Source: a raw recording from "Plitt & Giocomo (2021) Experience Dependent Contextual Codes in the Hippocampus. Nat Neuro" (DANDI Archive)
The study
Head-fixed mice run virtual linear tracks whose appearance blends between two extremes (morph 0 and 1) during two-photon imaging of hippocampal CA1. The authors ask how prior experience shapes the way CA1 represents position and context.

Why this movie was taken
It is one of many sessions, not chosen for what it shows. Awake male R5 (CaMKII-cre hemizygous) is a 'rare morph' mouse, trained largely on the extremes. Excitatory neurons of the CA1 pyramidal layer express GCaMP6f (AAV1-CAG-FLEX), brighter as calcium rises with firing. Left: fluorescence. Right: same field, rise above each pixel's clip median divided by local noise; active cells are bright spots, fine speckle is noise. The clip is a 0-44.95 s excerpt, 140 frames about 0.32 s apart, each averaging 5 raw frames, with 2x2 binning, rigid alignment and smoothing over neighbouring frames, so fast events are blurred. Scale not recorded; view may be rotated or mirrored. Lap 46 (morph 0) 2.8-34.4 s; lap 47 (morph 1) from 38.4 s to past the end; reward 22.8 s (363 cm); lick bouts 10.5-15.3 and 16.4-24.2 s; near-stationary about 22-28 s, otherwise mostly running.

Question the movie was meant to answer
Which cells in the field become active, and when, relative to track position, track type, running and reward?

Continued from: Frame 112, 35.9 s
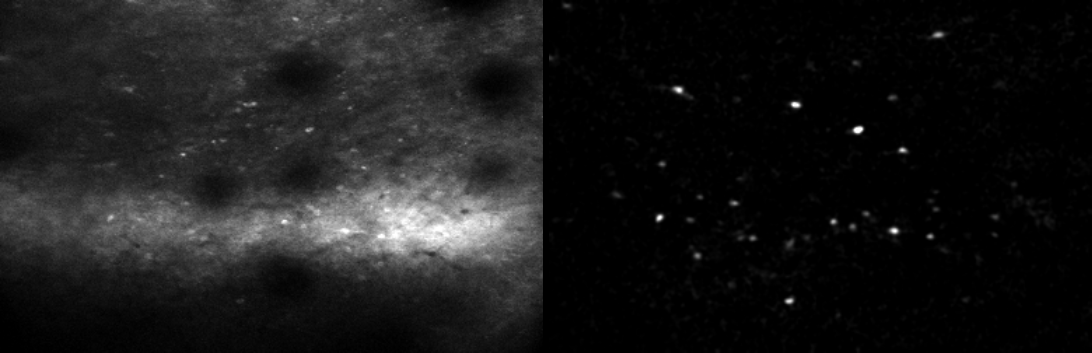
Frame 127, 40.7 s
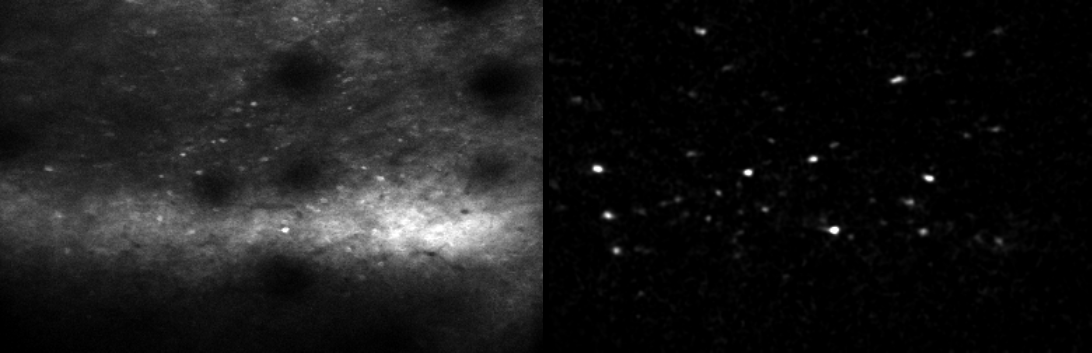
CA1 quiets between laps, then builds a new active set that straddles the start of lap 47 (morph 1) at 38.4 s. Most lap-end sources are weak or gone by 36.9 s, with two on the streaked side fading more slowly. One streaked-side source near a vessel shadow is intense by 37.5 s, clear in raw fluorescence, and stays strong through 39.1 s before nearly fading by 40.4 s. Its rise precedes the lap, so morph 1 track position cannot have triggered it; its firing probably continues across the transition.

A band soma and a patchy arbor at the layer's far end are lit at 38.2 s. The far-distal source that fired from about 15 to 20 s on lap 46 then flares at 38.8–39.5 s. There it was active late in the approach to reward, here within the first tens of centimetres, so it does not mark one place on both tracks. By 40.1 s several streaked-side sources have joined; three stay bright at 40.7 s while a neighbour and a band soma fade and another band soma becomes intense. This staggering fits early place fields, but running or lap onset could contribute, and one morph 1 pass cannot establish remapping.

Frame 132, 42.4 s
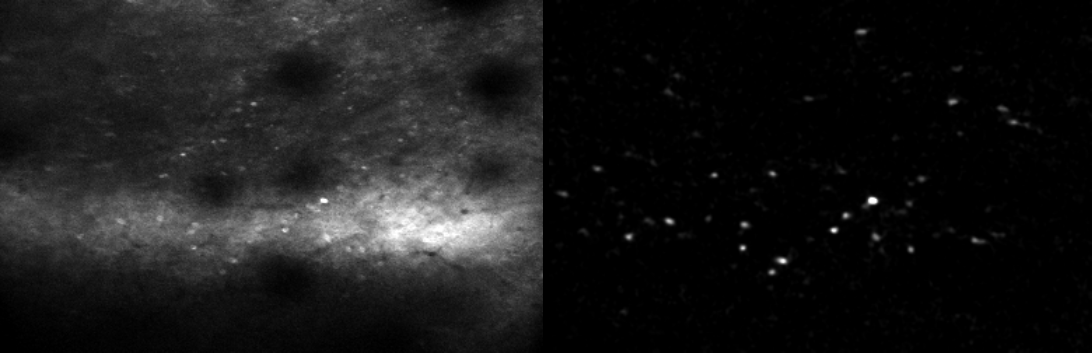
CA1 shifts its strongest activity from the streaked side into the pyramidal band as the mouse moves into lap 47, much as it did early in lap 46, though that similarity does not show the same cells firing. Two of the bright streaked-side sources fade by 41.4 s, while the distal elongated one, probably a dendrite, holds until then and is almost gone by 42.0 s.

The intense band soma loses its thin process by 41.4 s and then dims gradually. Meanwhile a probable soma at the band's edge climbs from faint at 41.1 s to intense by 41.7 s, clear in raw fluorescence, and stays bright, implying continued firing. A small source between the two emerges by 42.4 s, as others strengthen at the band's opposite edge. Far from the layer, a line of segments lights up from 42.0 s, probably one dendrite.

This overlapping handover between neighbours favours cell-specific firing over a focal slip. With no licking or reward recorded here, early morph 1 place fields are plausible, but running and time since lap onset remain confounded.

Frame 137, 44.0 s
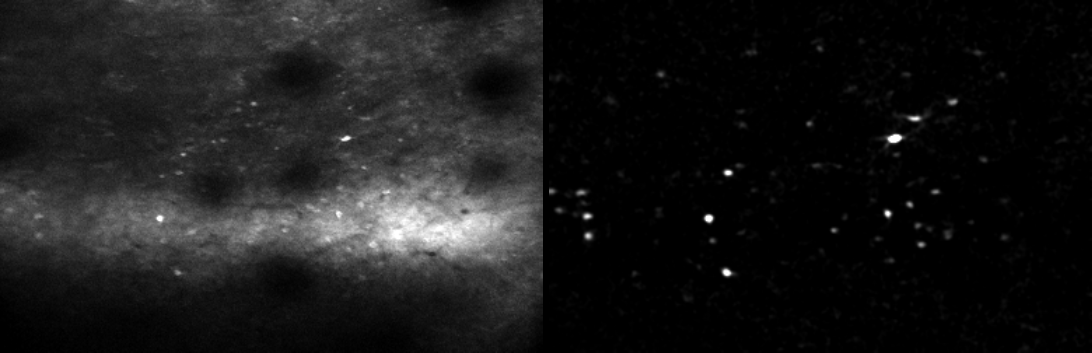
CA1 replaces the band-edge cells that led the start of lap 47 with a new, staggered group as the mouse runs on. The band-edge soma intense at 42.4 s weakens by 43.0 s and is almost gone by 43.7 s, and the small source beside it is gone by 43.3 s. The band soma active since about 40.4 s holds to 43.3 s, then fades by 44.0 s. The distal line of segments fades together by 43.3 s, as one dendrite would.

A new band soma is strong by 43.0 s and stays so, followed by one at the band's opposite edge at 43.3–43.7 s and a streaked-side source at 43.7 s. Farther from the layer, a source climbs from faint at 42.7 s to intense by 43.3 s, clear in raw fluorescence. Fine processes and an elongated neighbour appear only from 43.7 s. It is probably a displaced neuron or dendritic branch point whose calcium built up until thin branches rose above the noise.

The stagger fits successive morph 1 place fields, unproven on one lap.

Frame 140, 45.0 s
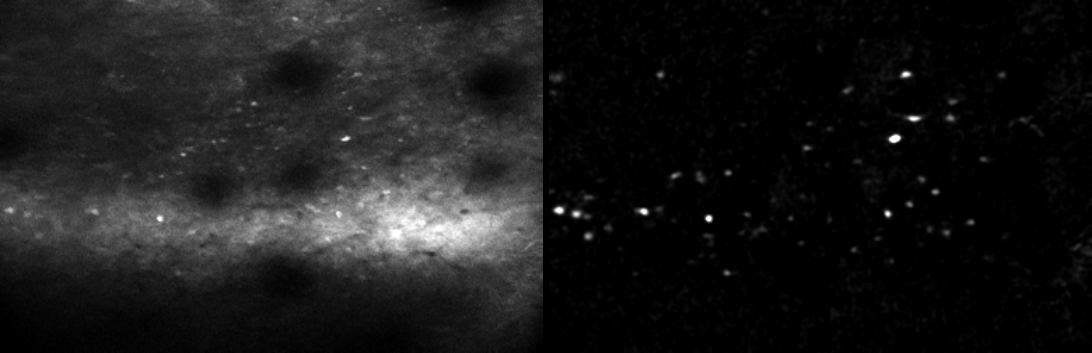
CA1 is still exchanging active cells as the clip ends, about 6.6 s into lap 47, with new firing concentrated at one end of the pyramidal band. A probable soma there, faint at 44.0 s, is bright by 44.3 s and intense by 44.6 s. Its immediate neighbour strengthens with it while a third beside them fades. A tailed band source, absent at 44.0 s, follows by 44.6 s, and both it and the first soma show in raw fluorescence.

The soma at the band's opposite edge and a streaked-side source decay over the same frames, while the band soma active since 43.0 s dims only slightly. The tissue itself shifts slightly over this last second, but opposite trends between neighbours still favour cell-specific firing. Farther out, the displaced neuron or branch point loses its fine processes by 44.6 s but keeps a bright core, and a separate source beyond it rises through 45.0 s.

By this point, of 26 sources strongly active over the first 200 cm of lap 46 and 45 over the same stretch of lap 47, only three are shared, no more than chance. That is what context-specific place fields would give, but one pass per track type cannot separate context from lap-to-lap variability, running and elapsed time.

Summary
CA1 pyramidal cells fire sparsely. Each burst lets in calcium, so GCaMP6f brightens and then fades over several hundred milliseconds, and activity passes as overlapping transients between small groups; the active pattern is largely replaced within about two seconds. The set turned over before lap 46 (0–2.6 s), while the mouse was already running, then shifted from the streaked side into the band by 7.8 s. Recruitment grew as the mouse braked (from 8.1 s) and stayed high through its slow, licking approach, peaking at 14.6–14.9 s and again at 21.0–21.7 s. One far-distal source stayed bright from about 15 to 20 s and fired again at the start of lap 47. Much of the approach group faded around reward (22.8 s), and activity was sparsest at standstill (24.3–25.2 s). A band-edge cell fired alone at 24.6 s, then again from 28.5 s together with about seven others, before the mouse had moved, and was gone by 31.7 s as it left. Turnover continued between laps at full running speed, then a staggered sequence accompanied lap 47 (38.4–45 s). The tissue shifted slightly at about 8.4–9.1 s and after 43.7 s, too little to explain the turnover.

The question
The movie answers this partly. It shows clearly which sources become active and roughly when. Running speed does not set the number of active cells: about 2–5 sources were strongly active at once early in lap 46 at 35–41 cm/s, about 7–13 during the approach at 9–13 cm/s, and one or two at full standstill. Some cells fell silent while licking or running continued (12.0, 23.6, 31.7 s), so neither alone sustains them. Rises before reward (20.4–22.0 s) cannot be reward responses. On track type, only three sources were shared between the first 200 cm of lap 46 (26 active) and lap 47 (45 active), no more than chance. In recordings from another mouse, laps on the same track shared two to four times more cells than chance, while laps on different tracks shared none beyond it. This supports different cell sets for morph 0 and morph 1. With no repeat of either track in this clip, however, place tuning and remapping of these cells are not established, and position, speed, licking and time change together.

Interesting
First, cells kept activating at standstill (24.3–28.8 s) with position fixed at 366 cm, ending in a near-synchronous group at 28.5–29.1 s that included sources active near 26.8 s. This could be rest-like reactivation, or time or launch coding. The event is fairly certain, its cause is not. Simultaneous ripple recording and many stops would test it. The turnover between laps is different, because the mouse was running.

Second, one far source flared with fine processes three times on one lap (9.7, 12.6 and 29.8–30.4 s), near 222, 251 and 366 cm, so it has no single place field there. A different source did so at 43.7 s. They could be displaced neurons or dendritic events. I am moderately sure they are neuronal structures, but thin processes may simply reach noise sooner. Fast volumetric imaging of sparsely labelled cells would separate these.

Third, an arbor or fibres beyond the band brightened alongside band somata (12.9–14.9, 34.3 s), but faded by about 35 s while several somata strengthened. Shared input or a focal shift could explain this, and my confidence is low. A calcium-independent second fluorophore would expose focal motion, and tracing would identify the fibres.

